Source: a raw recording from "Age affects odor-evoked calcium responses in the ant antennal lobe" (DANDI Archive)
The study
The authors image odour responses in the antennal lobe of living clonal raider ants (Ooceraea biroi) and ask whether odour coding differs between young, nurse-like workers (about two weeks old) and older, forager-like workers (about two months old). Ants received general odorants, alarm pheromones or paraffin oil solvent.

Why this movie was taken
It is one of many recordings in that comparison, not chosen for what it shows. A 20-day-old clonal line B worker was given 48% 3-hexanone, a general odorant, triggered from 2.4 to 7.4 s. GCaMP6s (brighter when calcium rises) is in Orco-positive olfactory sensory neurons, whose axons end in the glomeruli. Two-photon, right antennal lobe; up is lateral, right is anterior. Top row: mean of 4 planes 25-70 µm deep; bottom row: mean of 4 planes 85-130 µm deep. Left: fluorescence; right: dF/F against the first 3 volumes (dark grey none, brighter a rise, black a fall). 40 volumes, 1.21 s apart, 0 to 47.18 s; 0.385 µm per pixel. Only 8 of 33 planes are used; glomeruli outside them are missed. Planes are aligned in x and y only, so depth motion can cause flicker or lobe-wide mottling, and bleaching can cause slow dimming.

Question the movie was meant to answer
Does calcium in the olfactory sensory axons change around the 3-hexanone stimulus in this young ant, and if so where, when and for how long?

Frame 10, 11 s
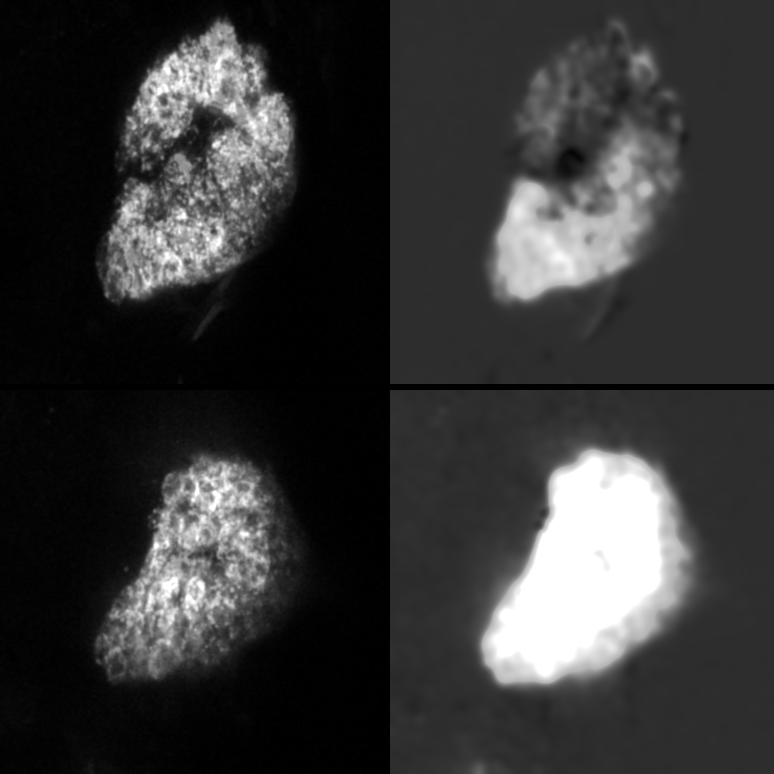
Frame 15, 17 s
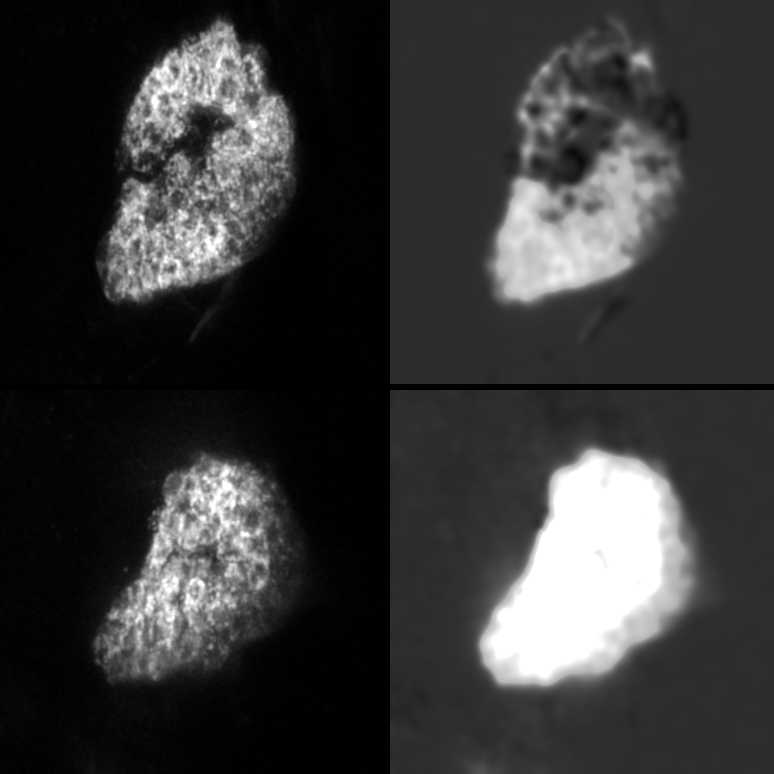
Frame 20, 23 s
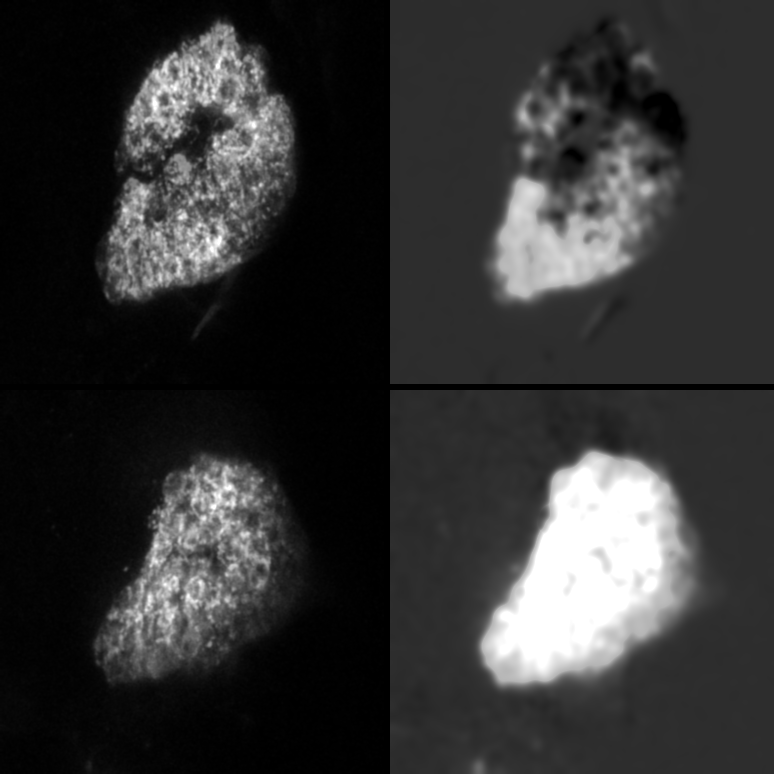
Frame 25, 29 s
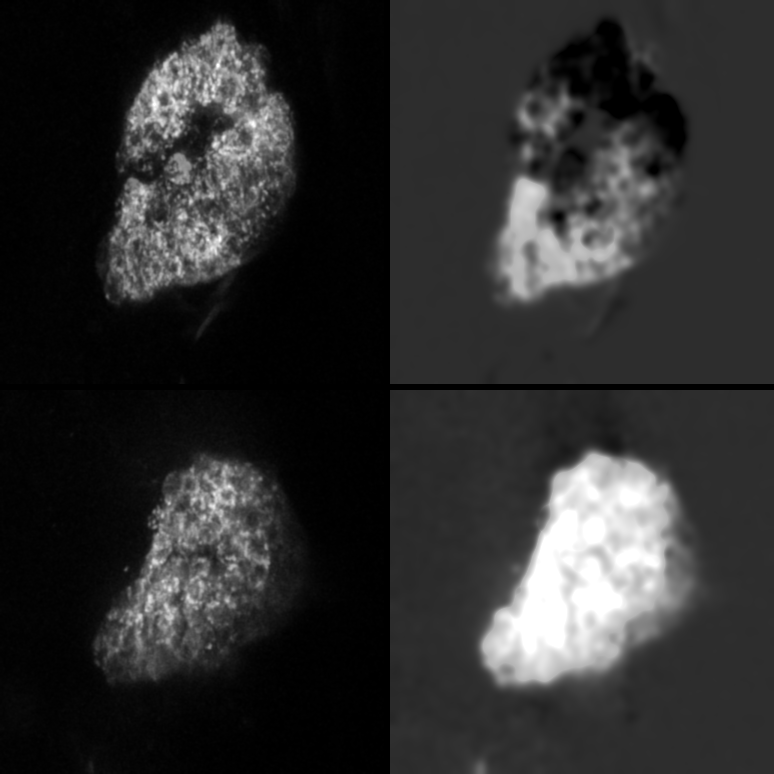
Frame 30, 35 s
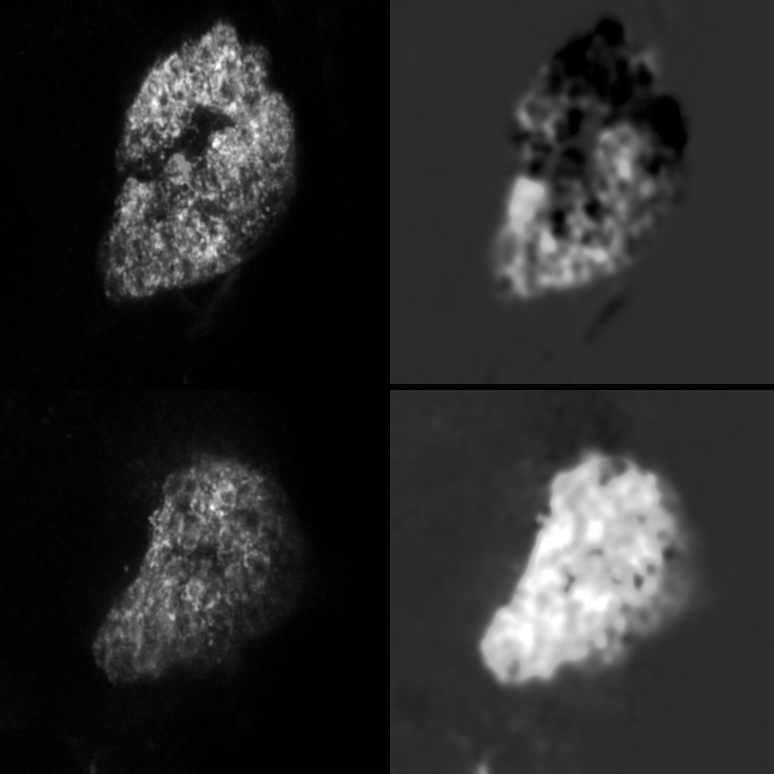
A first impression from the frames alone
One glomerulus-sized unit joins late, after odour off, and outlasts all its shallow neighbours. Frames: this unit lags the territory beside it, then doubles its dF/F from 10 to 11 s, about 3 s after the trigger ended. It keeps about three quarters of its peak at 29 s and nearly half at 47 s, when the territory is near baseline. It stays visible in both brain positions. Established: low receptor sensitivity should delay onset but also shorten the response as odour clears, so late-on with last-off is not a simple sensitivity effect. Inference: slow calcium clearance, a slowly closing receptor, delayed store release, or drive through presynaptic circuitry in a single glomerulus. The notes report the same behaviour with isopropanol in this ant, which points to a property of the glomerulus more than of the odorant.

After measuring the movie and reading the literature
A small antennal-lobe patch that stays lit longest
In one young ant, a small patch of scent-nerve endings stayed bright about 40 seconds after a strong odour in two of three recordings, with its outer edge lighting up late, but the third recording did not show this.

The tests that would settle this could not be run: separate planes with depth registration, an odour-delivery trace, strong repeat trials and an atlas match. One test that could be run, the same ant's other 3-hexanone recording, came out against the claim: the lobe responded weakly and the patch did not persist clearly.

What is seen: odour fills the axon endings of an ant's olfactory neurons with calcium, glomerulus by glomerulus. In this 20-day-old ant a patch of about 9 by 14 um at the lateral end of the posterior territory kept 43% of its peak to the end of the movie, while posterior tissue kept 5%. Decay constants were about 40 and 14 s. With the same mask, the isopropanol recording gave 30 and 14 s. The count is therefore 2 of 3 recordings, in one ant.

The timing claim needs trimming. The patch was rising during the stimulus, and its half-rise at 10.9 s is the shallow layer's median. The doubling at 10-11 s is shared with anterior and deep tissue. Only the lateral strip is nearly silent until frame 8 or 9; the medial part starts with the territory and decays at an intermediate rate. 'One sharp unit' may be two glomeruli or mixed planes.

In other ants, two strongly responding recordings have their largest shallow residuals in a roughly similar place, judged by eye. But their onset mostly matches the shallow median and persistence is widespread, so the full claim holds in 0 of 3 other ants.

Averaging matters. Four planes 15 um apart are merged, so the patch could combine glomeruli, or gain signal as the brain shifts in depth. Depth jitter moves patch and posterior tissue oppositely, by 6-8%. In late frames most like baseline the lateral strip is still 3.9-fold above baseline; the medial part falls to 1.35. This weakens the artefact reading without excluding it. An indicator ceiling is unlikely, because deep regions of similar peak recovered further.

I favour a real, slowly decaying response of one or two glomeruli (60%), with depth mixing the chief rival (25%). Mechanism is untested, as is dependence on strong drive, which rests on one weak trial.

The source paper reports broad responses in young ants, but not this patch in the text read. The nearest opened work shows prolonged, glomerulus-specific sensory-axon responses in flies. What is left as new is one ant example of a known kind.

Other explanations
(1) Depth mixing as main cause (about 25%). For: the patch borders a dim gap, its baseline is low, planes are 15 um apart and averaged in fours, texture drifts, and jitter moves patch and posterior tissue oppositely. Against: 6-8% jitter, at least 3.3 in baseline-like late frames, and the same place and order with isopropanol. The check uses texture of the dorsolateral lobe, which activity can also change, and only 12 late frames, so it weakens this rival without excluding it.
(2) Lingering odour read by a sensitive receptor (about 10%). For: outlasting its neighbours. Against: a sensitive unit should start early, and the lateral strip starts late. No delivery trace.
(3) Slow calcium clearance, store release, a slowly closing receptor or presynaptic drive: all fit within the best explanation and are untested. Tau of 39.9 and 30.1 s is one trial per odour and does not separate them.
(4) Low baseline: inflates percentages but does not by itself set the decay fraction.
(5) Indicator ceiling: unlikely.

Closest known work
Nearest opened: PMC5960692 (passages). Drosophila sensory axons, glomerular calcium, 10 s odours, responses classed on, off and prolonged, odour- and glomerulus-specific. Same: responses outlasting the odour in particular glomeruli. Left as new: one example in an ant, with a late lateral strip, in 2 of 3 recordings.
PMC5696509 (passages): Drosophila sensory neurons have fast and slow responses; slow ones are generally not back to baseline in 15 s, and stimulus dynamics alone do not set response speed.
PMC11265976 (opened): same dataset; broad responses in young ants, slower PGb decay in old ants; this patch not described in the text read.
PMC2841603 (not opened, abstract opening only): odour-similarity maps in Camponotus.
PMC13733831 (keyword search only, no match).
The group's earlier imaging study (reference 18) was not found.

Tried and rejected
Sideways drift (shift <=0.5 px) and display clipping (<=0.4% of pixels). Indicator ceiling. Depth state as sole cause of the lateral strip's signal: weakened, not excluded. The patch as simply the top of deep tissue at the same xy: that rises earlier and keeps 0.19 of peak. A lobe-wide late-on, last-off rule: onset and residual fraction correlate only 0.12 in the shallow layer. The late-pattern match with isopropanol as proof of identity: baselines match equally well. A private post-odour trigger for the patch: the step is shared.

